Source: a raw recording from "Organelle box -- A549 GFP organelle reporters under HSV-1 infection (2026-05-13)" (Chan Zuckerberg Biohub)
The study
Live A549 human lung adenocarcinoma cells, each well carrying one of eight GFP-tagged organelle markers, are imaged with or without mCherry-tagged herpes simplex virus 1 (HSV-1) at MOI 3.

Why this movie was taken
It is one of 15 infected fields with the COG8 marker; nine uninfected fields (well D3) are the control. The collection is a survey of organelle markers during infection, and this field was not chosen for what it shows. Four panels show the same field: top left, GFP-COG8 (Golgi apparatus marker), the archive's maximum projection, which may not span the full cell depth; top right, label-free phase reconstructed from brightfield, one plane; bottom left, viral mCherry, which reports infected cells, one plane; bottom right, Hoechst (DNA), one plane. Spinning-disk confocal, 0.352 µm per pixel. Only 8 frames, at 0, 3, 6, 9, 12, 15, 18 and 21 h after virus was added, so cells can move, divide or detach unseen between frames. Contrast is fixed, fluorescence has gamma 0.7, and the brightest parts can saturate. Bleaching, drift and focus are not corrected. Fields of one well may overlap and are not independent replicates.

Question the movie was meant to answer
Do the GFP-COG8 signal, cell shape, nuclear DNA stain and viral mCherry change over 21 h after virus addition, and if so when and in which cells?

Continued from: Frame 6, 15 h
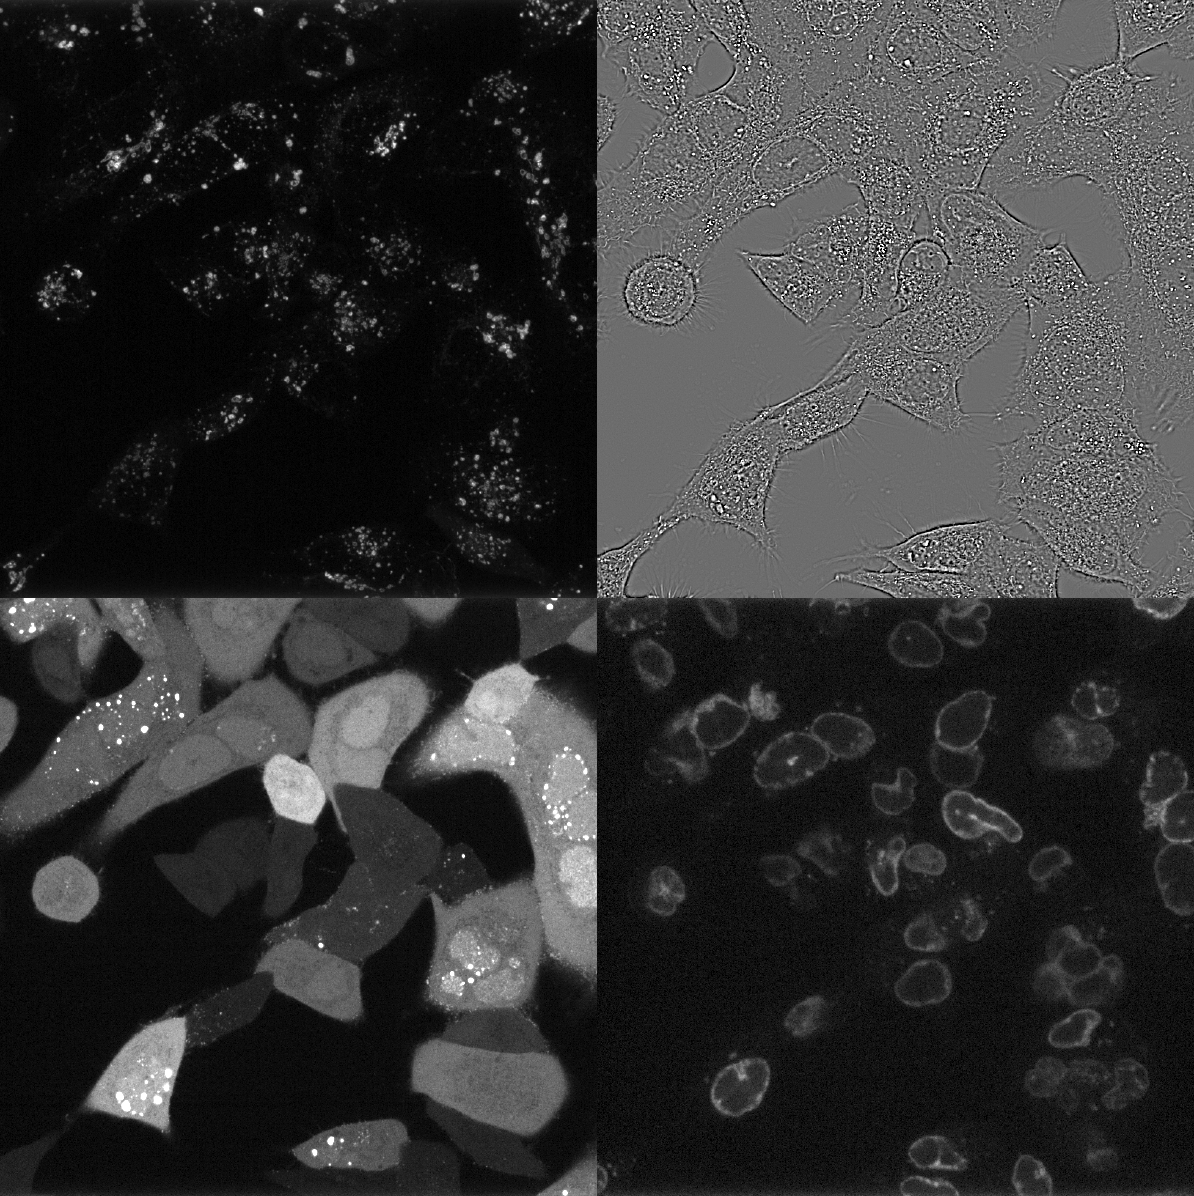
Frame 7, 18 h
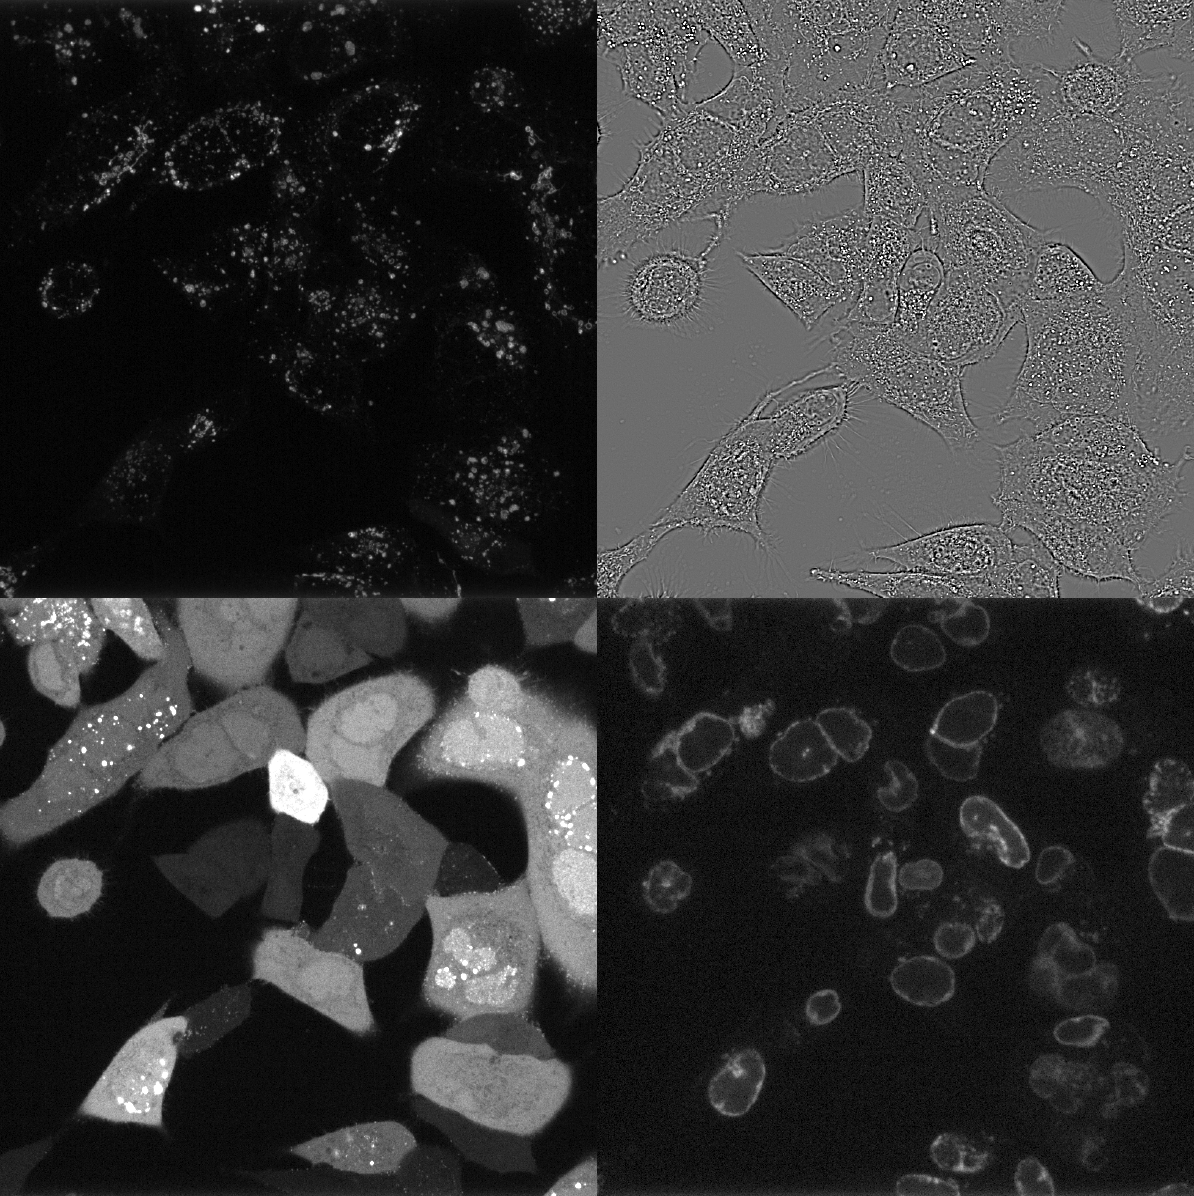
Infection is now remodelling the remaining Golgi and moving viral protein toward membranes, while most cells stay attached. The upper-middle holdout's COG8 patch has largely loosened into scattered puncta. Its binucleate neighbour to the left has drawn scattered COG8 bodies into a ring around both nuclei, so fragments can regroup at the nuclear periphery without rebuilding a ribbon. That cell has also withdrawn its long tail, so contraction may have crowded them inward. Microtubule change is another candidate: in other HSV-1 work the network radiating from the centrosome is taken apart [PMC2882321], and in fibroblasts new organizing centres form late beside dispersed Golgi membranes [PMC11265375]. Neither is visible here.

mCherry puncta now trace the boundary between the two central cells. If they mark particles, this fits the junction-directed spread known in epithelia, though transfer is not shown. The two keep slightly different mCherry levels on either side, so they have not merged.

The cell that joined the right-edge cell still shares its cytoplasm; mCherry fills its enlarged nucleus and bodies sit around it, as around the other nuclei there.

The left sphere has stayed round without dividing, weakening mitosis further, and the contracted upper-right cell is now spherical. A dim lower-left cell has also narrowed, leaving fibres; its nucleus is small but hollow. Several central cells remain dim and one stays essentially at background, so expression still differs widely.

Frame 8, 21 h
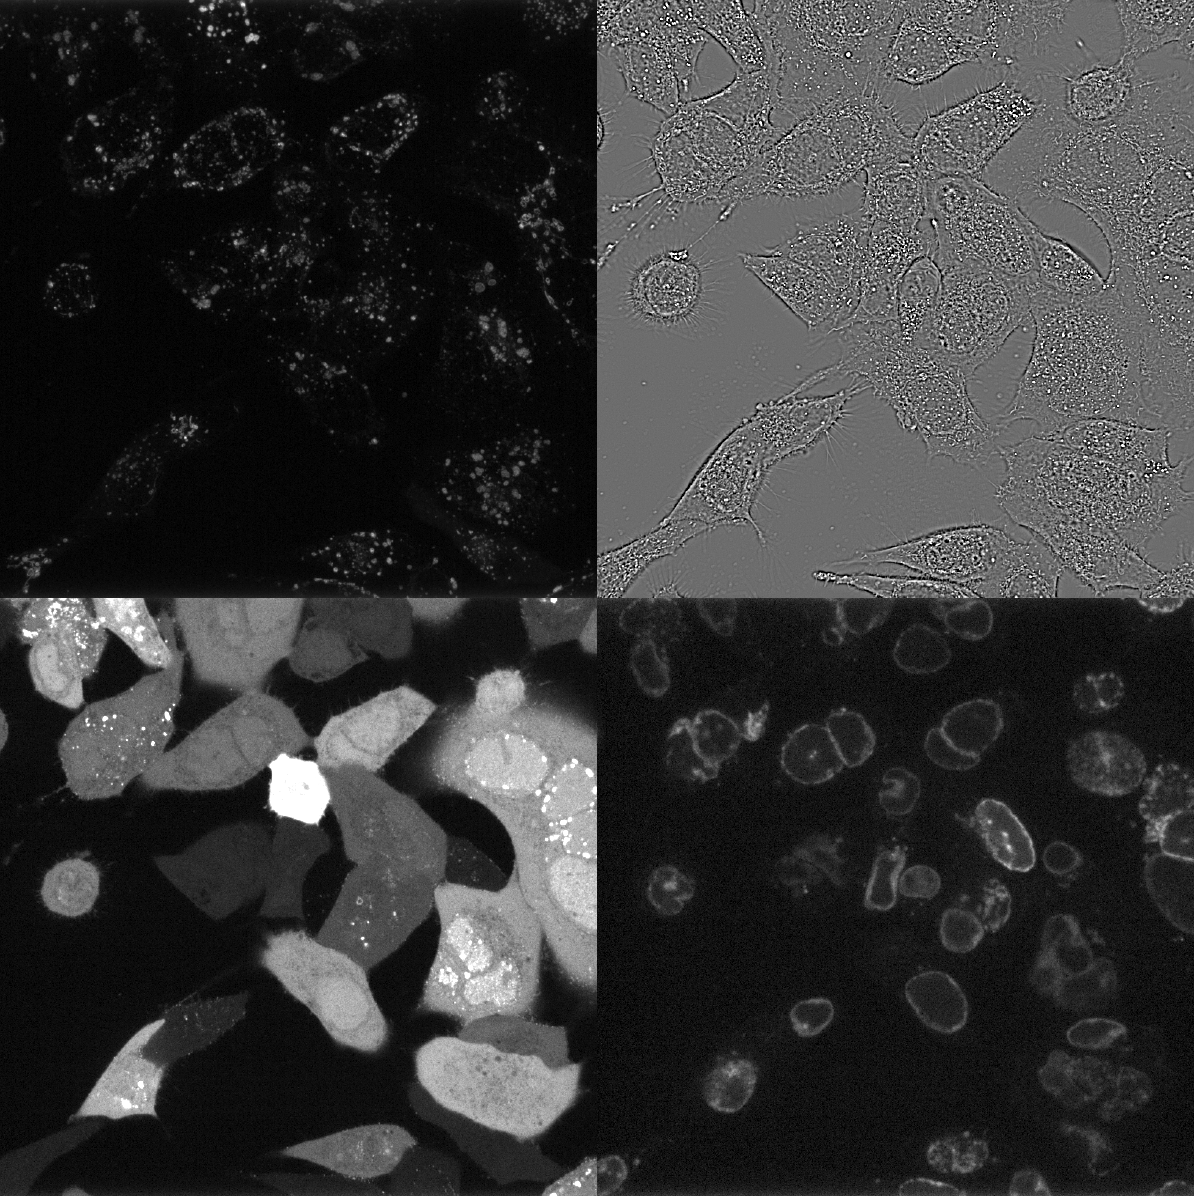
Late infection is now pulling in some cell bodies while the COG8-marked Golgi fragments stay dispersed. The elongated upper-left cell has withdrawn its long left extension, leaving retraction fibres, and the upper-middle former holdout has drawn into a compact, spiky-edged shape; both probably reflect weakening adhesion with continued contractility. In both, COG8 bodies now ring the nuclear area, which in the former holdout also holds two nuclei. That strengthens the case for perinuclear regrouping, though the coincidence with shrinkage makes crowding at least as likely.

The mCherry line between the central cells has faded into scattered puncta, so the evidence for junction-directed spread is weaker than I suggested at 18 h. The narrowed lower-left cell looks flatter again and now laps over its bright neighbour, so its retraction was not a steady path to death. That neighbour has narrowed and its DNA has become granular, possibly late chromatin breakdown, though focus could explain the DNA change.

The spheres remain attached, and several central cells remain dim despite altered nuclei. The small cell at background mCherry still has evenly filled rather than hollow DNA, the one place where absent expression and an unhollowed nucleus go together. By 21 h, Golgi and nuclear remodelling is widespread, without mass detachment.

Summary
In uninfected cells, the COG complex supports vesicle recycling within the Golgi, and GFP-COG8 marks a compact juxtanuclear ribbon. That pattern largely held through 3 h, while cells divided and spread into the gap. At 6 h, viral mCherry became detectable in a few cells, one with its Golgi already in separate bodies, and many cells began retracting. By 9 h, mCherry covered half the field, unequally, and many nuclei had host DNA pushed to the rim around dark areas, probably viral replication compartments. By 12 h nearly every cell expressed mCherry, most Golgi ribbons had become rings and vesicles, and many nuclei were hollow. From 9 to 15 h several neighbours lost the boundary between them and came to share cytoplasm, probably by virus-induced fusion. From 15 to 21 h Golgi fragments dispersed further, and in several contracting cells they ringed the nuclei. Some round cells re-spread, others became persistent spheres, and most stayed attached. Viral takeover of nucleus and membranes, known from other HSV-1 work, fits this course, with each cell on its own schedule.

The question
All four features change. GFP-COG8 fragments first in isolated cells at 6 h; large gathered patches hold 89% of its area at 6 h, 69% at 9 h, 38% at 12 h and 6% at 21 h, against 88–91% at 21 h in two uninfected fields. mCherry appears between 3 and 6 h, covers 9%, 51% and 68% of the field at 6, 9 and 12 h, reaches nearly all cells, and keeps rising in many; one small central cell stays essentially at background. DNA margination is possible at 6 h, widespread at 9 h, and leaves hollow nuclei from 12 h. Open space falls from 12% to 6% by 3 h, then rises to 24% by 9 h and stays there, whereas uninfected cells nearly close their gaps; individual infected cells round and re-spread without one direction. A second infected field from this well shows the same Golgi and nuclear changes on a similar schedule. The uninfected fields keep compact ribbons and filled nuclei, so the changes go with infection, though wells differ and three-hour gaps hide cell identities. The brightest COG8 signal falls to 29% of its start, but only to 71–98% in those uninfected fields, so bleaching alone is unlikely; dispersal itself dilutes it. Hoechst also drops to under 60% by 6 h here but not there; single-plane focus may contribute.

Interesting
1. Infected cells probably fuse. The right-hand pair with a boundary at 9 h shares level cytoplasm and clustered nuclei at 12 h, and an upper-right cell joins the right-edge cell between 12 and 15 h. Two upper-middle cells may have merged by 9 h. Other touching cells stay distinct for hours. Confidence is moderate to high for the first two, lower for the last; overlap or failed cytokinesis could mimic it, and lobed or paired nuclei also occur without virus. Mix cells with two cytoplasmic labels, add a membrane dye, and image every few minutes.

2. mCherry level and nuclear remodelling separate. Central cells stay dim through 21 h despite altered nuclei, beside one that saturates; only the cell at background keeps evenly filled DNA. Viral genomes may replicate while reporter expression lags. I am fairly sure of the difference, not the cause. Stain ICP8 and early and late viral proteins, and count genomes per cell.

3. Dispersed COG8 bodies ring nuclei at 18–21 h. Reorganized microtubules may gather them, or contraction may crowd them, since the clearest cases shrank at the same time. The pattern is clear in a few cells; the mechanism is a guess. Image tubulin with COG8 and another Golgi marker, and add nocodazole late or inhibit contractility.

